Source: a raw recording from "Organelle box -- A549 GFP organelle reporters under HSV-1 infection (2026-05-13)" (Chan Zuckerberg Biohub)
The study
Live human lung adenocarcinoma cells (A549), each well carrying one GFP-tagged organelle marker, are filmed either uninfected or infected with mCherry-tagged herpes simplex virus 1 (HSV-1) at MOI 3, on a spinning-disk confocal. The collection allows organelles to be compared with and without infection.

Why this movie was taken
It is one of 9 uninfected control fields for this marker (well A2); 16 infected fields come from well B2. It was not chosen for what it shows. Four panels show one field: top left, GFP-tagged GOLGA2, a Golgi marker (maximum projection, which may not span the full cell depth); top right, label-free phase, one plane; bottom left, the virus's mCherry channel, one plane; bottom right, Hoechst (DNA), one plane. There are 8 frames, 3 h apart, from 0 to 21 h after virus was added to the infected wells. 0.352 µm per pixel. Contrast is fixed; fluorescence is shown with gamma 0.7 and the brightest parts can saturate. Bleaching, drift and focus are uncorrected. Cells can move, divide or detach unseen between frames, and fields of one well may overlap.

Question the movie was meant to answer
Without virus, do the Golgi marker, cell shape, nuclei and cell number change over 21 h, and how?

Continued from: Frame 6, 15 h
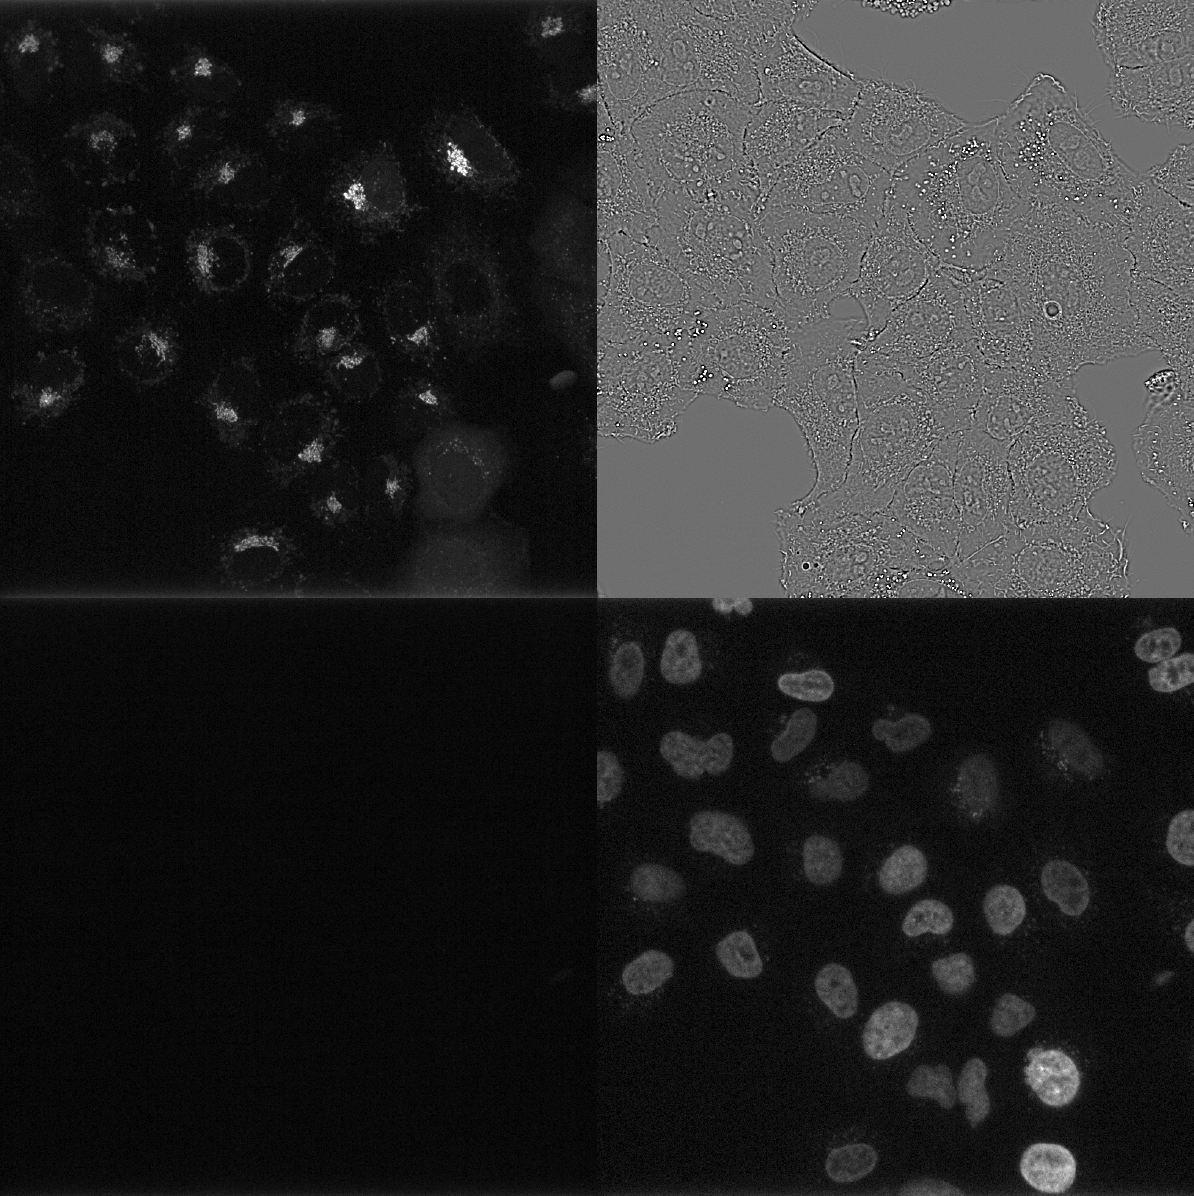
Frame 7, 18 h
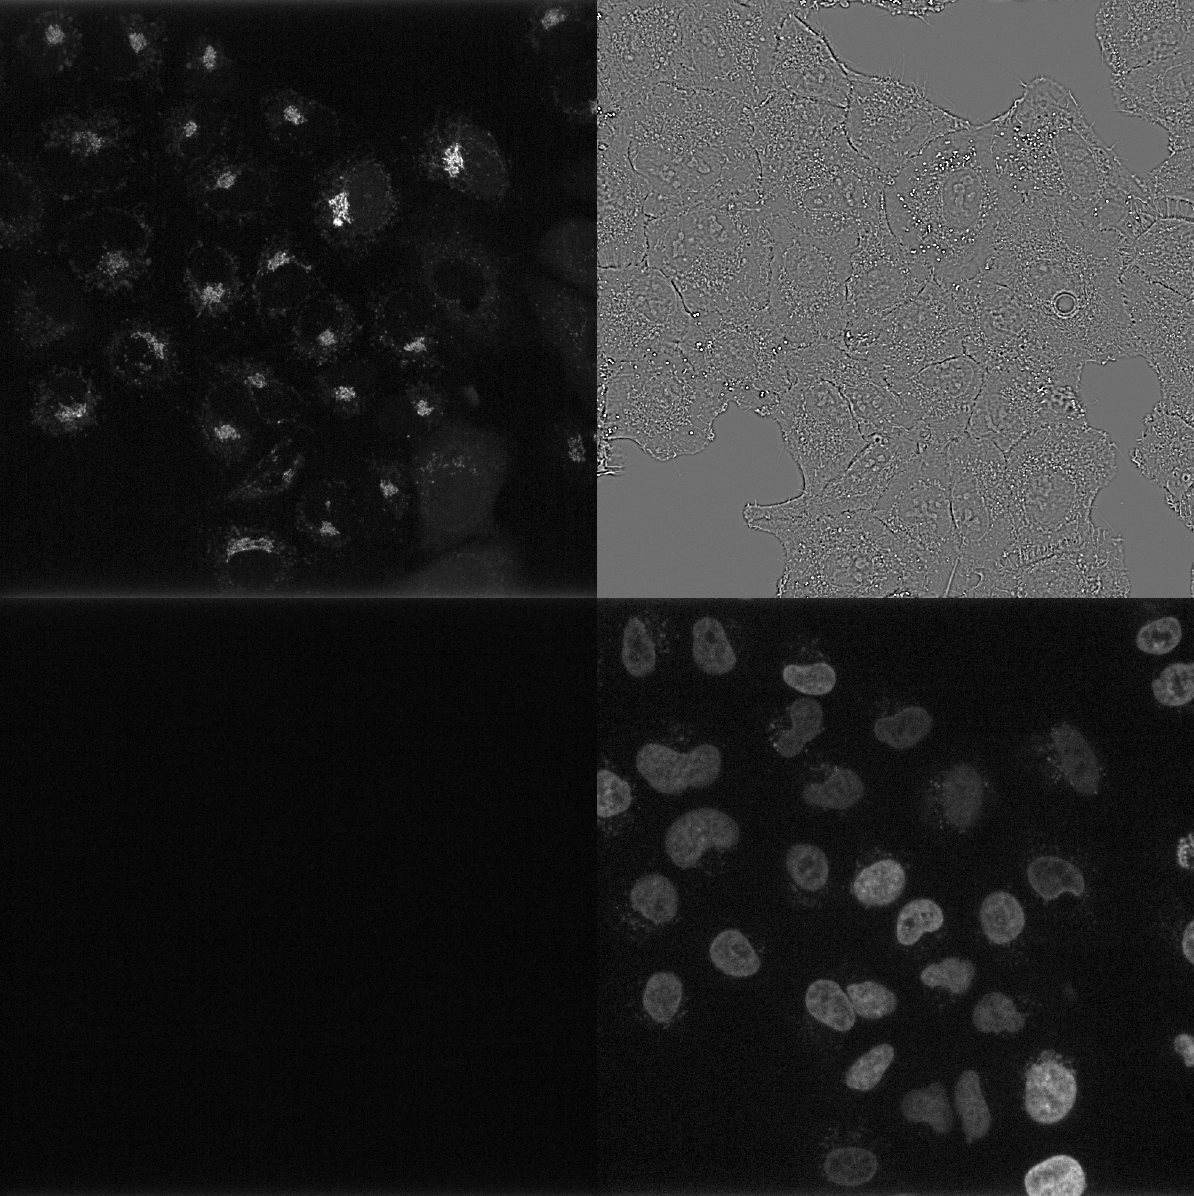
Another division finished in this interval. Below the centre, the cell with a large, Hoechst-rich round nucleus has been replaced by two smaller nuclei with a new cell border in phase, each holding close to half of its Hoechst signal. One daughter has a small, loose GOLGA2 cluster, while the other's is strung out in pieces along its elongated body, so the ribbon is probably still relinking. The mother's Golgi was still largely clustered at 15 h, which fits dispersal being a late step before mitosis.

At the right edge, a further cell is in mitosis. Its smooth nucleus has given way to bright, condensed chromatin cut by the edge, and the cell has drawn in from its neighbours, leaving a fan of straight retraction fibres. Its GFP haze persists, with few puncta.

The inner gap has closed, making the sheet continuous there. In several interphase cells Golgi have compacted or become more reticular while staying juxtanuclear, including the loose one beside the left-hand kidney-shaped nucleus. That nucleus and the large right-hand cell's are now more deeply indented, without division. Lower at the right edge, a nucleus and Golgi have moved into view, adding no true growth. No virus signal appears.

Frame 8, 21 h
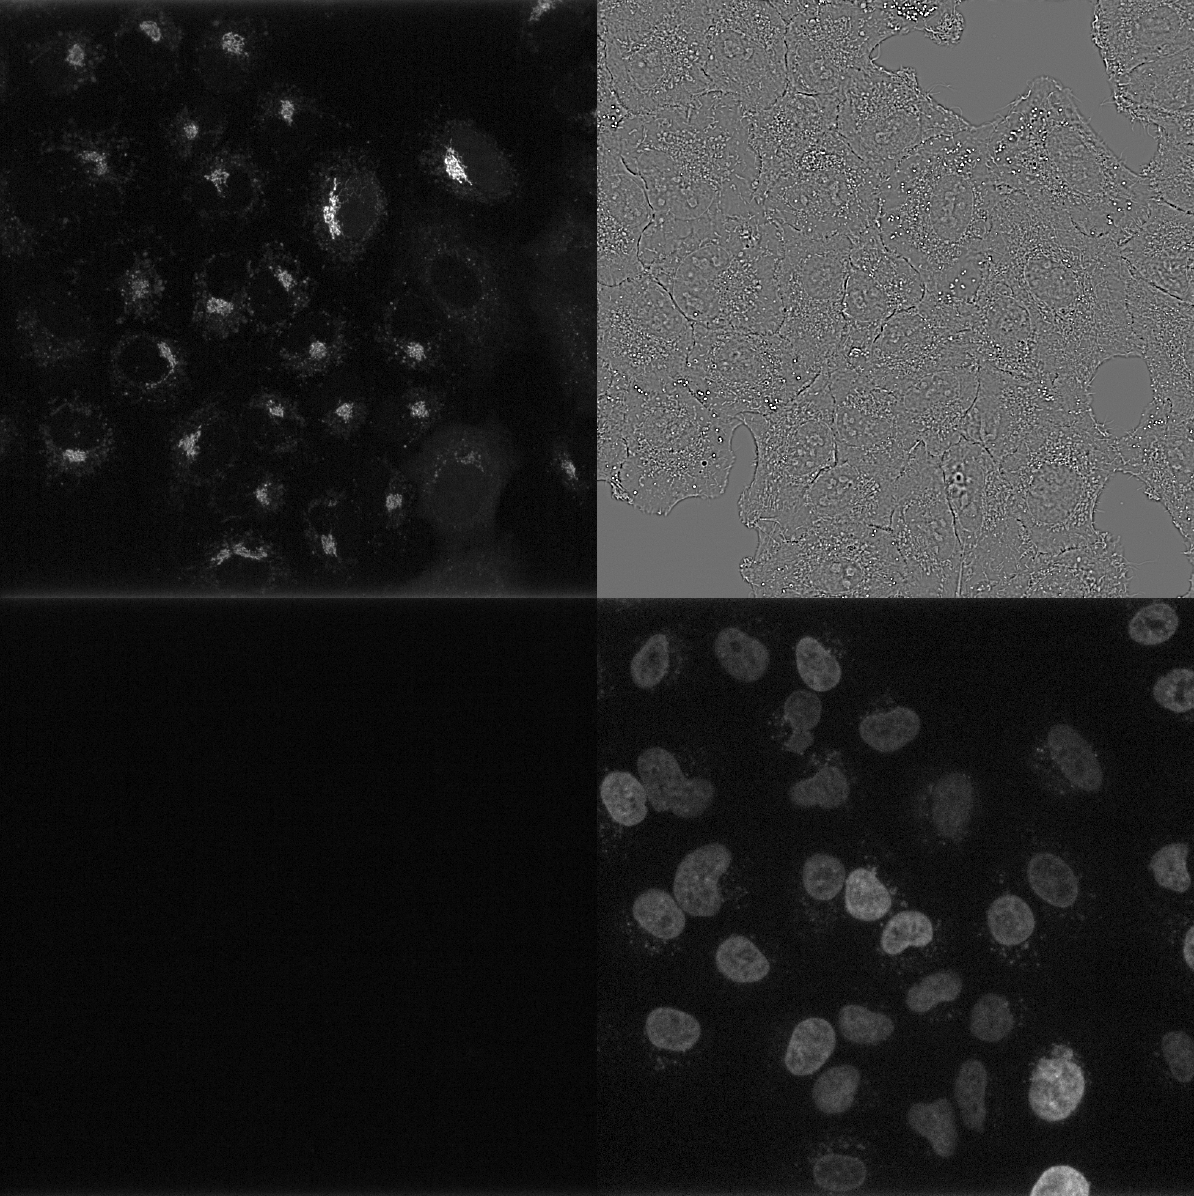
At the right edge, mitosis has ended: the cell that had rounded up has spread again, its retraction fibres are gone, and its condensed chromatin is replaced by a smooth, indented nucleus, probably one daughter with its sister out of view. No other division is evident; elsewhere the same nuclei can be followed, and the system is mainly relinking Golgi and spreading. Below the centre, the recent daughter's strung-out GOLGA2 has gathered into one compact juxtanuclear cluster, so ribbon relinking took no more than a further 3 h.

In the left-hand cells with indented nuclei, the Golgi sits in the notch, and in one the two have turned together from below the nucleus to its right side. Centrosomal microtubules may couple and indent them, but nothing here reports microtubules, and the Golgi may just occupy an existing notch. The large right-hand nucleus has become oval again, so its notch was reversible.

Neighbouring sheets have met at the right, enclosing a rounded gap. Over 21 h, then, uninfected cells divided, spread and transiently dispersed Golgi around mitosis, but interphase Golgi stayed largely juxtanuclear, with no detectable virus signal.

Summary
A549 cells form a motile, cycling epithelial sheet in which microtubules normally gather the cis-Golgi beside the nucleus. GOLGA2 shows that arrangement in most cells throughout. Around mitosis it is taken apart and rebuilt: at 0 h a prometaphase cell has only GOLGA2 haze and puncta, and at 12 h a cell's Golgi encircles its nucleus. By 15 h that cell has been replaced by two daughters, each with a compact cluster. Daughters of other divisions appear by 3, 6, 12 and 18 h, and a right-edge cell caught in mitosis at 18 h has respread by 21 h. The strung-out Golgi of one 18 h daughter is compact by 21 h. Between divisions, ribbons stretch, loosen and regather, and travel with their nuclei.

Many nuclei that were lobed at 0 h become oval or kidney-shaped by 6 h. Cells spread, seal off the inner gap by 9 h, close it between 15 and 18 h, and meet at the right by 21 h. One clump was already dying at 0 h; no later death is evident.

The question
Partly answered. Interphase Golgi stayed mostly juxtanuclear without virus, with marked dispersal only around mitosis (0 h; 12 to 15 h) or in cells that were flat or low in GOLGA2. The area-weighted size of GOLGA2 objects held at about 32 to 37 µm² for 21 h and stayed broadly stable in a second control field, but fell from about 39 to 7 µm² in one infected field, so the control shows no such field-wide fragmentation. Cells flattened and filled gaps: cell-free area fell from about 37% to 11%. Many nuclei lost their early lobes, though a few were newly indented or lobed later. Nuclei in view rose from roughly 29 to 34, helped by divisions (3, 6, 12, 15, 18 h), but cells crossing the edges make this an imprecise growth rate. Mean nuclear Hoechst fell by about half, as it did in the second control field, so bleaching or dye loss is likelier than focus alone. With single-plane nuclei and 3 h gaps, mitotic durations and well-wide rates remain unknown.

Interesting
1. The large cell's two nuclei probably shared one mitosis: two adjoining cells, each with one large nucleus and its own Golgi, replace it at 15 h, and both nuclei are lobed at 21 h. The total Hoechst is unchanged and split evenly, which fits but does not prove this. It could turn binucleation into polyploidy. Moderate confidence; test with 5-minute histone and membrane imaging and DNA content.

2. Two lower-right cells combine strong Hoechst, diffuse GFP-channel haze and weak Golgi puncta, and neither divides. One of them was blebbing at 0 h and recovered. They may be stressed or arrested cells with poor dye efflux, or carry more DNA; the haze may be autofluorescence. A right-edge cell with similar haze but less Hoechst enters mitosis by 18 h, so haze alone does not mark arrest, and similar hazy cells occur in other fields. The pattern is clear, its cause uncertain. Test with untagged cells, GOLGA2 antibody, efflux inhibitors and p21 staining.

3. Left-hand Golgi sit in nuclear notches, and one pair turned together by 21 h. Centrosomal microtubules may push on the nucleus, or the Golgi may simply occupy an existing notch. Low to moderate confidence; test with centrosome imaging and brief nocodazole or dynein inhibition.

